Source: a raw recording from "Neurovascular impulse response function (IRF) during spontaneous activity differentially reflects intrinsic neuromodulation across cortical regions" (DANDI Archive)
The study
The authors image dorsal cortex of awake, head-fixed mice during spontaneous activity, recording population calcium, a neuromodulator and haemoglobin, with pupil, whisking and body movement as arousal measures. They test whether neuronal-haemodynamic coupling depends on neuromodulation.

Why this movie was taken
It is one resting-state recording of many, not chosen for its content and possibly uneventful. Male Thy1-jRGECO1a mouse Thy1_293, window over one hemisphere, anterior up (picture may be rotated or mirrored); edges of an implanted electrode array may show. Left: neuronal calcium (jRGECO1a). Middle: acetylcholine (GRAB-ACh). Right: total haemoglobin (dilating vessels brighten). All show the same field as change from each pixel's clip median, brighter is more. Black to white: calcium -6.9 to +9.0% dF/F, GRAB -19.8 to +20.9% dF/F, haemoglobin -2.0 to +2.0 µM. No stimulus; 181 frames, 0-54 s, 0.3 s apart; in middle and right panels every second frame is interpolated. Pupil 23-31% of eye diameter (recording median 30); whisking mostly above its median; largest movement value at 28-30 s. Maps are smoothed and haemoglobin-corrected (fluorescence); vessel artefacts may remain, motion and bleaching were not corrected, single cells are not resolved. Spatial scale not recorded.

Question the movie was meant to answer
How do calcium, acetylcholine and blood volume vary over space and time at rest, and how do they relate to each other and to arousal?

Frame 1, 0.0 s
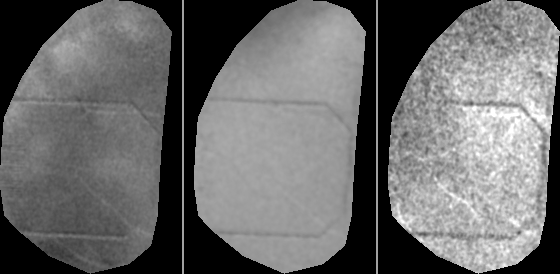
This is the dorsal cortex of an awake mouse, where three linked systems run without a stimulus. Excitatory, mainly pyramidal neurons carry jRGECO1a, so calcium reports their pooled spiking and local neuropil activity. Basal forebrain axons release acetylcholine, which GRAB-ACh senses outside the cells; in other work this release rises with whisking, movement and pupil dilation. Pial and penetrating arterioles widen about a second or so after local activity and can also respond to neuromodulators, so total haemoglobin reports blood volume. The recording asks how tightly these three follow one another as arousal drifts.

At the start, the cortex is not uniformly active. Neuronal calcium is near or below its clip median over much of the hemisphere, with modestly active patches in anterior cortex, probably frontal-motor. Acetylcholine is moderately above its median almost everywhere, lowest at the anterolateral margin, which fits diffuse cholinergic tone in a whisking animal, though uncorrected bleaching would also raise early values. Blood volume is high over medial and posterior cortex, including a thin oblique vessel, and lower anterolaterally. Blood volume thus does not match present calcium; it may reflect activity before the clip began, or arousal-related dilation. One frame cannot separate these.

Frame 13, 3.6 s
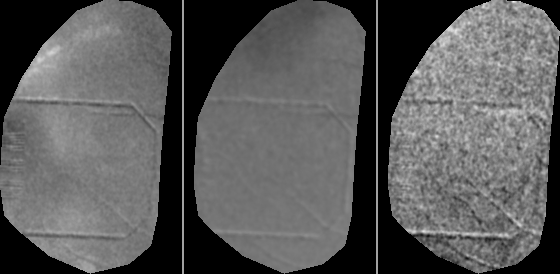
Cholinergic tone is falling across the whole hemisphere while local neuronal activity continues. GRAB-ACh drops from about 5% above its median to 2% below within 3.6 s, most steeply in the first 1.2 s, and stays lowest at the anterolateral margin. Such a broad, quick decline probably reflects reduced basal forebrain release plus clearance by acetylcholinesterase; slow bleaching is now a weaker explanation for the high start.

Neuronal calcium does not follow that decline. Weak activity moves among regions: a posterior patch, possibly visual cortex, is active at about 1.8 and 3.0 s, then anterolateral and central-lateral cortex become active, so local circuits keep firing as acetylcholine drops.

Medial pial vessels just behind and in front of the array's anterior edge stay swollen with blood from 0 to 3.0 s, most at 2.4 s, and return to baseline by 3.6 s. The same vessels darken in the fluorescence maps, as absorbing blood would make them, so this is probably a real dilation, perhaps answering activity before the clip. Around it, blood volume falls by 0.6 s, recovers broadly by 2.4-3.0 s, then declines, most posteriorly. Such fast, near-global swings may include breathing, pulsation or motion, and the oblique vessel's shifting bright-dark edges leave dilation there uncertain.

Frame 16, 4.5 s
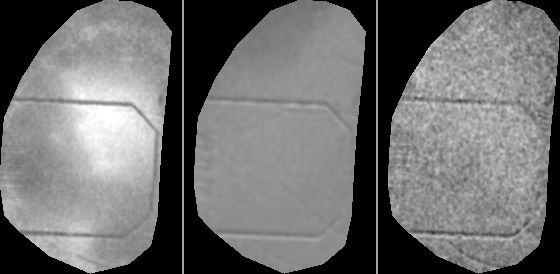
A large population of central-medial cortical neurons now fires nearly together, the strongest event so far, and it falls in a period of raised body movement (4-6 s, about twice the recording median). Anterolateral calcium fades by 3.9 s, and weak activity remains centrally. At 4.2 s a small focus appears beside the midline, and by 4.5 s a broad area, probably limb-trunk sensorimotor and neighbouring parietal cortex and reaching into motor cortex in front of the array, is near the top of the calcium range while lateral cortex stays quieter. Recurrent and thalamic excitation probably recruit it within 0.3 s, too fast to tell spread from near-simultaneous activation.

Acetylcholine reverses its decline: GRAB-ACh has risen from about 2% below to slightly above its median by 4.2 s, when calcium is also starting to rise, and is higher still at the burst, with anterolateral cortex lagging. Because acetylcholine is sampled only every 0.6 s and the 4.5 s map is interpolated, it cannot be ordered against the burst. A movement-linked arousal upswing could drive both; such diffuse tone cannot by itself set the burst's location.

Posterior blood volume recovers, but no focal increase matches the burst, as expected if vasodilation lags by about a second.

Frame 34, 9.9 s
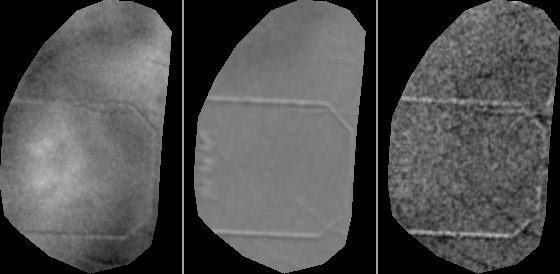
The central-medial burst was brief, and local vessels probably answered it. Calcium there has collapsed by 5.4 s, when blood volume is highest over much the same medial territory, about 1 µM up. The patch still stands out at 6.0-6.6 s despite a hemisphere-wide fall. A lag of roughly 1-2 s and the matching location fit neurovascular coupling, with active neurons and astrocytes relaxing nearby arterioles, though this is one event. Total haemoglobin then swings widely, up at 7.2 s, down at 7.8 s, up by 9.0 s and down again by 9.6 s, without matching calcium; such global swings may be systemic, respiratory or motion-related.

Neuronal activity shifts instead of stopping. Anterolateral neurons are active at 5.4 s, and a weaker, broad activation strongest in posterior and central-medial cortex comes at 7.8 s. Frontal cortex peaks briefly at 9.3 s, and central-lateral cortex, perhaps whisker somatosensory, strengthens through 9.0-9.9 s.

Acetylcholine stays about 5% above its median through 8.4 s, overlapping the raised body movement of 4-8 s, then falls to near its median by 9.9 s. The lateral activity therefore grows as cholinergic tone falls, so tone alone does not set local firing.

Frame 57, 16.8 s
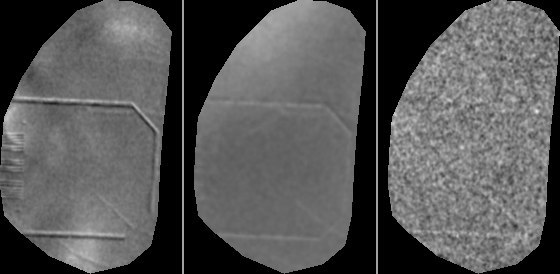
Acetylcholine develops a front-to-back difference while the neurons settle into weaker, shifting activity. The lateral burst has already given way to a lateral and anterolateral drop by 10.2 s, a posterolateral patch follows at 10.8 s, and calcium is nearly uniform at 12.3 s. At 13.5 s neurons become active together over much of the hemisphere, most along the lateral margin, frontally and posterolaterally, the largest event of this stretch. It fades within 0.6 s to modest central activity; posterior cortex strengthens at 15.3-15.6 s, and a frontal-medial focus stands out at 16.8 s.

Acetylcholine steps up by about 5% between 13.2 and 13.8 s, around that broad activation, so a brief shared drive, perhaps a small arousal change, could reach both. The step is largest anterolaterally, where GRAB-ACh stays raised through 15.6 s and slightly above median at 16.8 s while the rest of cortex falls below. Anterolateral cortex was previously lowest, so poor sensor expression alone cannot explain that lag. Basal forebrain projections are topographic, so release may differ by region, though residual haemodynamic signal is possible.

Blood volume climbs back from its 9.6 s low to slightly above median at 11.4 s, including posterolateral cortex. This could answer the lateral burst but overlaps it only partly; volume then stays near its median, apart from a hemisphere-wide rise at 16.2 s.

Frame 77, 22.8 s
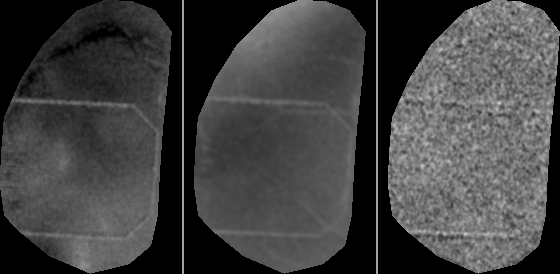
The cholinergic difference between anterolateral and more posterior cortex widens and then narrows, so it is more than a passing dip but not a steady state. GRAB-ACh falls everywhere to about 18.0 s, climbs most in anterolateral cortex to a peak near 19.8 s, about 8% above central cortex, then recedes until by 22.8 s the whole hemisphere is below its median, central-lateral cortex lowest and the anterolateral margin least reduced. Regionally different basal forebrain release would fit. Body movement is at its resting level throughout, in keeping with the low overall tone, although whisking continues.

Neuronal activity keeps switching territory. Anterolateral and lateral calcium drops sharply by 17.7-18.3 s while a central-medial patch holds its level; calcium then nearly evens out, small lateral and posterolateral foci appear at 20.4-20.7 s, and frontal calcium falls again at 21.6 and 22.8 s as small central-lateral and posterior foci persist. The frontal falls may include reduced firing, but the frontal vessels darken with them, so imperfect haemoglobin correction probably exaggerates them.

Blood volume rises broadly at 18.6-19.2 s, about a second after the central-medial activity, but without matching its shape. The oblique vessel brightens, then darkens by 19.8 s, so dilation and displacement remain hard to separate.

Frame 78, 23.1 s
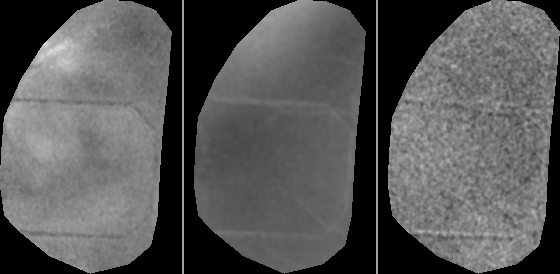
Neurons across the hemisphere appear to rebound together, most clearly in anterolateral cortex. Calcium rises from nearly 3% below its median to above it within 0.3 s, and a compact anterolateral patch, perhaps in frontal-motor cortex, becomes the strongest site. Synchronous recurrent and thalamic drive could recruit neurons this fast. A bright streak within the patch follows the vessel that was dark at 22.8 s, so imperfect haemoglobin correction probably inflates the jump there. The array edges mostly change because tissue beside them brightens, and they shift little, so displacement is not the main cause. The diffuse part of the patch, and the rise over lateral cortex away from that vessel, are the better evidence for firing.

Acetylcholine rises too, by about 2.6% over the hemisphere, keeping its raised anterolateral, low central-lateral pattern. This map is interpolated between samples 0.6 s apart, so it shows that tone is turning upward around the rebound but not which came first. Blood volume is slightly lower medially, with no focal match to the patch; any vascular response would be expected later.

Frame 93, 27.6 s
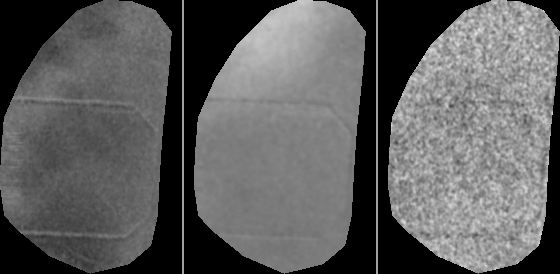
Acetylcholine wavers and then climbs across the hemisphere while average neuronal activity returns to slightly below its median, so the two move apart again. GRAB-ACh rises by 24.0 s, peaks frontally around 24.6 s, dips to about 5% below its median by 26.4 s, then recovers sharply to slightly above it by 27.6 s, with anterolateral cortex highest. Renewed basal forebrain release with a frontal bias would fit. Arousal measures do not mark it: body movement is at its usual level, whisking falls after 26 s and the pupil does not dilate.

Neurons lose the 23.1 s rebound by 24.0 s, as a posterior patch briefly outlasts the rest, then fire in small shifting groups: frontal, lateral and posterior at 24.6 s, lateral at 25.2 s, and compact central-lateral plus broader central-medial at 26.1 s. The extreme frontal calcium trough at 26.1 s flips within 0.3 s to a frontal and lateral rise while posterior calcium drops; the array edges move at 25.8-26.1 s and frontal vessels mark both phases, so displacement and imperfect haemoglobin correction leave silencing and firing there doubtful. Posterior neurons are active at 27.3 s, then quieten.

Blood volume is high at 24.0 s, drops widely by 25.2 s while frontal acetylcholine stays relatively high, then rises by 27.0-27.6 s. Acetylcholine alone therefore does not explain vascular volume, and systemic swings or movement remain possible.

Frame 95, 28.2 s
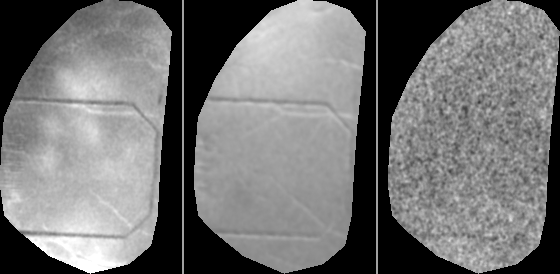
Neurons across most of the hemisphere become active together as the mouse enters its period of largest movement (28-30 s), probably reflecting motor output and the sensory feedback it brings. Calcium rises first over posterior and medial cortex at 27.9 s, with a small central-medial focus. By 28.2 s that focus has widened, other patches have joined it in central-lateral cortex and just in front of the array, and the posterior pole is strongest, near the top of the range, while the frontal and lateral margins lag. Motor, somatosensory and visual networks are probably recruited through thalamic and corticocortical input. The oblique vessel brightens in both fluorescence maps, so some vessel artefact contributes; the diffuse, growing patches are the safer evidence of firing.

Acetylcholine surges with them, GRAB-ACh climbing by 4-5% in 0.6 s, most in frontal and anterolateral cortex, as movement-linked basal forebrain release would predict. The pupil gives no support for a general arousal shift, being at its smallest of the clip in this movement period, though pupil changes can lag cholinergic activity by half a second or more (PMC5105162). Blood volume falls widely, most in central cortex and least posteriorly. Any dilation answering this burst should come later, so the fall is probably systemic or movement-related.

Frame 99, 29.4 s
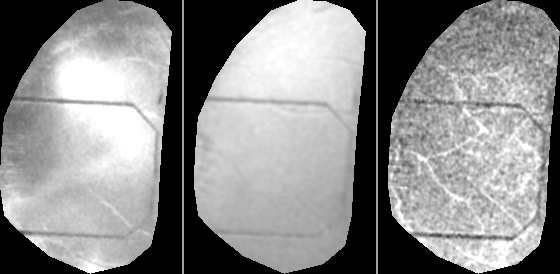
Movement-related firing intensifies in motor and medial sensorimotor cortex while arterioles begin to open. The wide calcium rise dips at 28.5 s as a medial focus grows. That focus is strong by 28.8 s, the patch in front of the array saturates by 29.1 s, and the two merge into a band by 29.4 s. Posterior and central-lateral neurons stay active at 4-6%, below the posterior peak of 28.2 s, and the lateral margin never rises much above 1%, so a motor-medial maximum stands on a widespread activation. Thalamic and recurrent excitation of limb and trunk networks could produce it.

Acetylcholine climbs everywhere, nearing the top of its range frontally but reaching only about a third of that posteriorly, as movement-linked basal forebrain release would predict; sensor expression may add to the gradient.

Total haemoglobin is lowest at 28.8 s, except posteriorly, then branching vessels fill by 29.4 s. Branches running in different directions brighten together without paired dark edges, so this is the clearest dilation so far. It follows the 27.9-28.2 s calcium onset by about 1-1.5 s, and the tissue gains most over posterior and medial cortex, where firing began, and least along the quiet lateral margin, which fits local coupling. Conducted dilation, acetylcholine or other movement-related signals may add to it.

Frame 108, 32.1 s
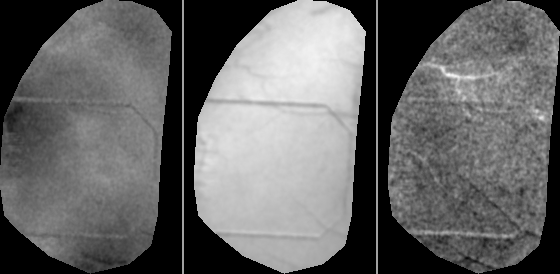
Arterioles now deliver the clearest local blood-volume response so far, and it sits over the cortex that fired most. As the motor-medial calcium band fades (still strong anteriorly at 30.0 s, gone by 30.6 s), branching vessels around it brighten strongly by 30.0-30.3 s, and the tissue between them fills by 30.6 s, about 1.2-1.8 s after the band formed. Feeding vessels leading the tissue suggests arteriolar dilation followed by downstream capillary filling. The broader rise at 29.4 s has already faded posteriorly by 30.0 s, so posterior vessels gave only a brief response to the shorter posterior peak, or a systemic component preceded the focal one.

Acetylcholine peaks everywhere at 30.0-30.6 s, saturating frontally and reaching only about 9% posteriorly, then sinks slowly to about 12% above its median on average by 32.1 s; dark vessel lines there suggest incomplete haemoglobin correction. Release that outlasts the firing, or slow sensor decay, could explain this plateau.

Blood volume recedes faster, leaving mainly one anterior vessel bright and posterior cortex below its median, so high acetylcholine alone does not sustain it. Neurons briefly reactivate centrally and anteriorly at 31.5-31.8 s, then quieten, most in lateral cortex.

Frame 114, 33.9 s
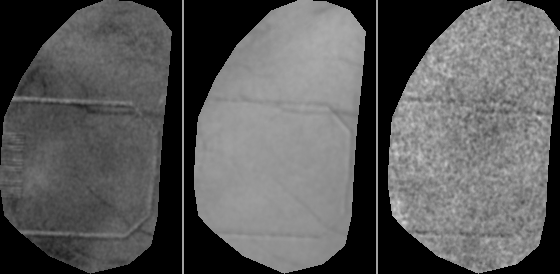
Cholinergic tone now subsides from its movement-related peak. GRAB-ACh drops steadily across the hemisphere, from about 12% to 4% above its median between 32.1 and 33.9 s, fastest frontally, leaving only a small frontal excess. Body movement has fallen too, so reduced basal forebrain release plus breakdown by acetylcholinesterase would explain this. Because the signal can fall this fast, the earlier high plateau was more likely sustained release than slow sensor decay.

The anterior vessel fades steadily and is nearly lost by 33.6 s, consistent with a dilated arteriole regaining tone after its local drive ended. Total haemoglobin elsewhere bottoms at 33.0 s, then rises broadly by 33.6 s, without branching vessels or a matching calcium burst. That swing is probably systemic or motion-related, and it occurs as acetylcholine falls.

Neurons show weak posterior and central-medial activity at 33.0-33.3 s, with a small posterolateral focus. Calcium then drops widely at 33.6 s and further by 33.9 s, leaving faint anterior and later central-lateral patches; firing has probably fallen, though sharpened array edges suggest some displacement.

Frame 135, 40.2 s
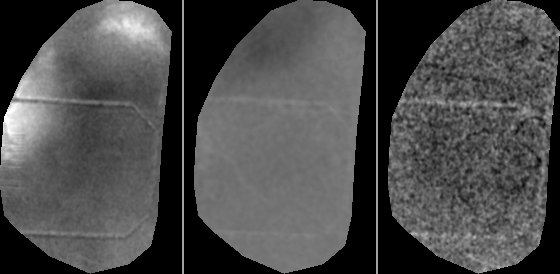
Two distant groups of neurons now fire together while acetylcholine is low. Lateral cortex saturates the calcium range and a frontal-medial patch is nearly as strong, yet central-medial cortex between them is quiet. This pattern resembles coupled sensory and motor areas, perhaps whisker or orofacial, which share reciprocal excitatory connections. Both patches are diffuse, so displacement is an unlikely cause. Before this, calcium sank over the whole hemisphere from 34.2 s to its deepest mean level at 35.4 s, most in lateral and anterolateral cortex, and recovered by 36.0 s. This is probably a lull in firing after the movement episode, exaggerated where dark vessels show imperfect haemoglobin correction. Posterior bursts, probably in visual cortex, came at 38.1-38.7 s and again at 39.3 s.

Acetylcholine sinks to about 2% below its median, and the earlier frontal excess reverses: anterolateral cortex becomes lowest through 38.1-40.2 s. Regionally weaker basal forebrain release would fit. Strong local firing therefore does not need high cholinergic tone.

Blood volume dips at 34.8 s, recovers posteriorly by 36.0 s, jumps everywhere between 37.8 and 38.4 s, and lingers longest posteriorly at 39.0 s before falling. The jump is too broad and too early to answer the posterior burst, so it is probably systemic; the posterior remainder could be a local response. Any response to the present firing should come later.

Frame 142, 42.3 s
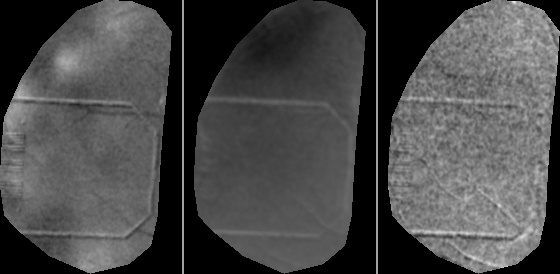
The paired sensory-motor burst is brief, and cholinergic tone sinks further as it ends. Lateral calcium weakens by 40.5 s while frontal activity spreads, then mostly the frontal-medial patch remains at 40.8 s. By 41.4 s both have collapsed, as feedback inhibition and loss of recurrent drive could produce. Smaller groups of neurons then take turns: lateral at 41.7 s, central-medial at 42.0 s and a compact anterolateral focus at 42.3 s. The dark, vessel-lined frontal and lateral margins at 41.4-41.7 s probably reflect movement or poor haemoglobin correction more than silencing.

GRAB-ACh falls broadly, fastest between 40.8 and 41.4 s, and stays lowest anterolaterally, where the new focus nevertheless fires. This fits falling basal forebrain release and again separates local firing from tone.

Blood volume rises by 41.4 s, about when a response to the burst is expected, but across the hemisphere rather than over the two active areas, so systemic change remains likely. Posterior vessels stand out by 42.3 s; sharp array edges leave dilation there uncertain.

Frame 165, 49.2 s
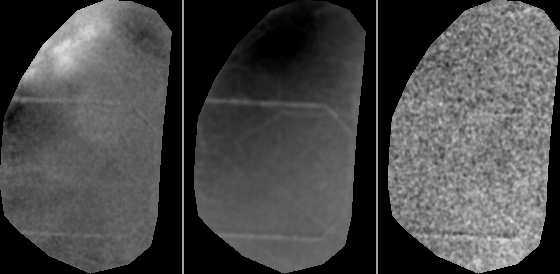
Anterolateral neurons now fire strongly while the cholinergic signal over much the same region is near its lowest, the sharpest separation of the two so far. Compact groups have taken turns throughout: the anterolateral focus is strong again at 43.2 s, frontal-medial and lateral groups fire at 44.4 s, and a bright posterolateral patch at 45.3 s while frontal calcium is deeply low. Calcium recovers almost evenly across the hemisphere at 45.9 s, a frontal-medial group fires at 48.0-48.6 s, and by 49.2 s it is quiet as a broad anterolateral band, possibly orofacial motor cortex, lights up. Recurrent and thalamic excitation probably recruit it; the array edges are faint, so displacement is unlikely.

GRAB-ACh sinks to its lowest at 45.6 s, about 12% below its median and 19% anterolaterally, steps up by 6% between 45.6 and 46.2 s around the even calcium recovery, then declines again, most anterolaterally, while posterior cortex stays higher. The step argues against bleaching alone. Body movement stays at its resting level although whisking is above median, so low basal forebrain output fits stillness better than whisking; residual haemodynamic signal is possible.

Blood volume stays near its median, lower at 47.4-48.0 s, without focal matches, so small systemic swings are likely. Any dilation answering the present band should come later.

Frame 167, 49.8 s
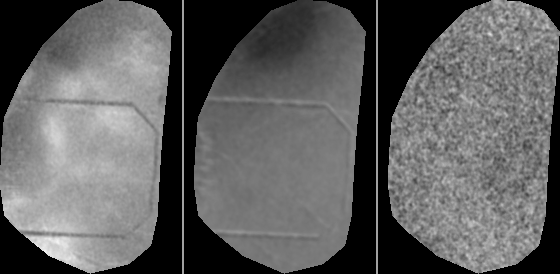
Neurons swap firing between regions and then become active across most of the hemisphere as cholinergic tone turns upward. The anterolateral band collapses by 49.5 s, while frontal-medial and lateral groups that were quiet at 49.2 s light up. By 49.8 s these foci have also faded: calcium is raised broadly, strongest in a central-lateral strip, a central-medial patch and the posterior pole, while anterolateral cortex is now less active than these. Feedback inhibition could end each local burst, with thalamic and corticocortical input recruiting the wider network. Fine stripes mark the lateral margin at 49.5 s, so slight movement may inflate the lateral focus; at 49.8 s the array edges darken because tissue around them brightens, with little shift, so the broad rise probably reflects firing.

GRAB-ACh rises broadly by about 6% in 0.6 s towards its median, leaving a smaller anterolateral deficit. Renewed basal forebrain release would fit, with body movement beginning to rise above its resting level, so a shared state change could drive both signals.

Blood volume dips slightly, mainly medially, with no local response to the anterolateral band yet; at 0.6 s, one may still be to come.

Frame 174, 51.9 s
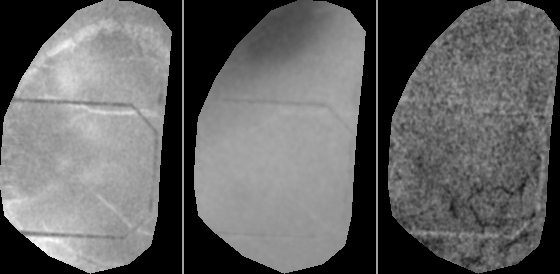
Cholinergic tone recovers as body movement rises, while blood volume falls. GRAB-ACh climbs steadily to about 3% above its median outside anterolateral cortex, which stays low, as regionally uneven basal forebrain release would predict. Total haemoglobin first rises across the hemisphere by 50.4 s and stays high through 51.0 s, then falls. The rise could answer the 49.2-49.8 s firing, but its breadth gives no local match.

At 51.6 s a branching set of posterior-medial vessels is darker than the tissue; the 51.9 s map is interpolated, so this rests on one sample. Branches running in different directions darken together without paired bright edges, which argues against displacement, but total haemoglobin cannot tell arterioles from veins. Brief venous emptying is a likelier cause than lasting arteriolar constriction: in running mice, draining and meningeal veins lose haemoglobin early, before tissue volume rises (PMC11931294). Rising acetylcholine thus accompanies falling blood volume, opposite to 29.4 s.

Neurons condense by 50.4 s into an anterolateral focus as calcium drops elsewhere. By 51.9 s broad activity returns, with a central-medial patch and another in front of the array; the curved frontal band and oblique line look like vessel artefacts.

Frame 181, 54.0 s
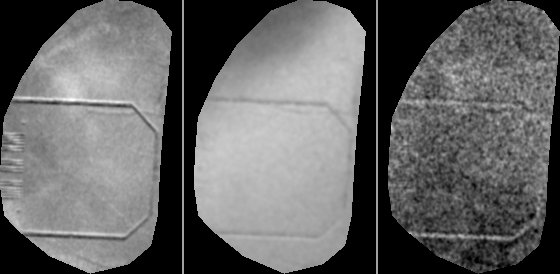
Medial sensorimotor and motor neurons fire in a strong shared burst, resembling the 28.8-29.4 s movement episode, as body movement stays above its median. At 52.2 s calcium saturates parts of central-medial cortex and of the patch in front of the array, with a compact central-lateral focus and posterolateral activity. Both areas rise within the same 0.3 s, but the medial firing fades by 52.5 s while the motor patch stays strong through 52.8 s, perhaps through recurrent excitation. The burst then subsides, and posterior calcium drops most at 53.4 s before partly recovering.

GRAB-ACh steps up by about 5% with the burst, reaches a plateau near 8% above its median from 52.8 s, and outlasts the firing, with anterolateral cortex still lowest. Movement-linked basal forebrain release would fit, although pupil and whisking are not raised.

Blood volume is low during the burst, then recovers anteriorly and medially by 53.4 s while posterior cortex falls further. Thin vessels brighten near the motor patch at 53.4 s, about 0.6-1.2 s after it peaks, and they follow the branches that dilated at 30.0-31.2 s. This place and delay fit neurovascular coupling, though the response is faint and the clip ends here. The dark posterior branches fade by 52.2 s, too quickly for lasting constriction.

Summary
In this awake cortex, pyramidal networks fire in brief, shifting groups, basal forebrain axons set a slower and broader cholinergic tone, and vessels sometimes answer local firing. Medial sensorimotor neurons fired together at 4.5 s, followed by raised medial blood volume at 5.4-6.6 s. As movement peaked, widespread firing at 27.9-28.2 s intensified into a motor-medial band by 29.4 s while posterior cortex stayed active. Branching vessels then filled, probably by arteriolar dilation, and focal blood volume peaked at 30.6 s. Acetylcholine rose with the movement, peaked at 30.0-30.6 s, outlasted the firing and fell steadily between 32.1 and 34 s. It sank to its lowest at 45.6 s, yet lateral and frontal neurons fired strongly at 40.2 s and anterolateral neurons at 49.2 s. From 49.2 s acetylcholine climbed again, and a shared medial-motor burst at 52.2-52.5 s preceded a faint response in the same anterior vessels at 53.4 s. Many hemisphere-wide blood-volume swings matched neither signal and were probably systemic or motion-related.

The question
The movie answers this partly. Calcium is patchy and changes within 0.3-1 s. Acetylcholine is broad and slower, larger in frontal than posterior cortex, with a distinct anterolateral zone. Averaged over the hemisphere the two are related (correlation about 0.7), and nine of the ten fastest acetylcholine rises come with a broad calcium rise; locally they separate (40.2, 49.2 s). Blood volume averaged over the hemisphere does not follow mean calcium, but over motor-medial cortex it does, peaking about 0.6 s later across the clip and 1-2 s after the strongest bursts (4.5, 29.4, 52.2 s). Its relation to acetylcholine changes: both rise at 29.4 s, but they oppose each other at 51.9 s. In 2 s averages, calcium and acetylcholine follow body movement (correlations about 0.8 and 0.6) but not whisking, and the pupil is smallest during the largest movement. Few events, residual vessel artefacts and slow acetylcholine sampling prevent a test of whether acetylcholine alters coupling.

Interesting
First, anterolateral acetylcholine drifts against the rest: low at the start, up to 7% high around 19-27 s, and about 5% low after 48 s. A fixed sensor gain accounts for its large peak at 30 s and much of its low at 42-46 s, but not for this slow drift, which was much weaker in another recording from the same mouse. Separate basal forebrain inputs or local haemodynamic residue could cause it. Confidence is low to moderate; image those axons there and posteriorly, with an acetylcholine-insensitive sensor as control.

Second, the three medial-motor bursts all fall in periods of raised movement, and the pattern recurs with movement in another recording from this mouse, without a consistent order between the two areas. A common thalamic or movement drive is likelier than a fixed relay. Confidence is moderate; align many recordings to movement onset, then silence medial cortex.

Third, the bursts at 29.4 and 52.2 s reach similar calcium levels and engage the same anterior vessels, but the second response is much weaker. The first burst lasted about twice as long and had about twice the acetylcholine, so either could set the gain. Confidence is low, because the first burst saturates the display and the clip ends early; compare bursts matched for calcium while blocking muscarinic receptors and measuring arteriolar diameter.

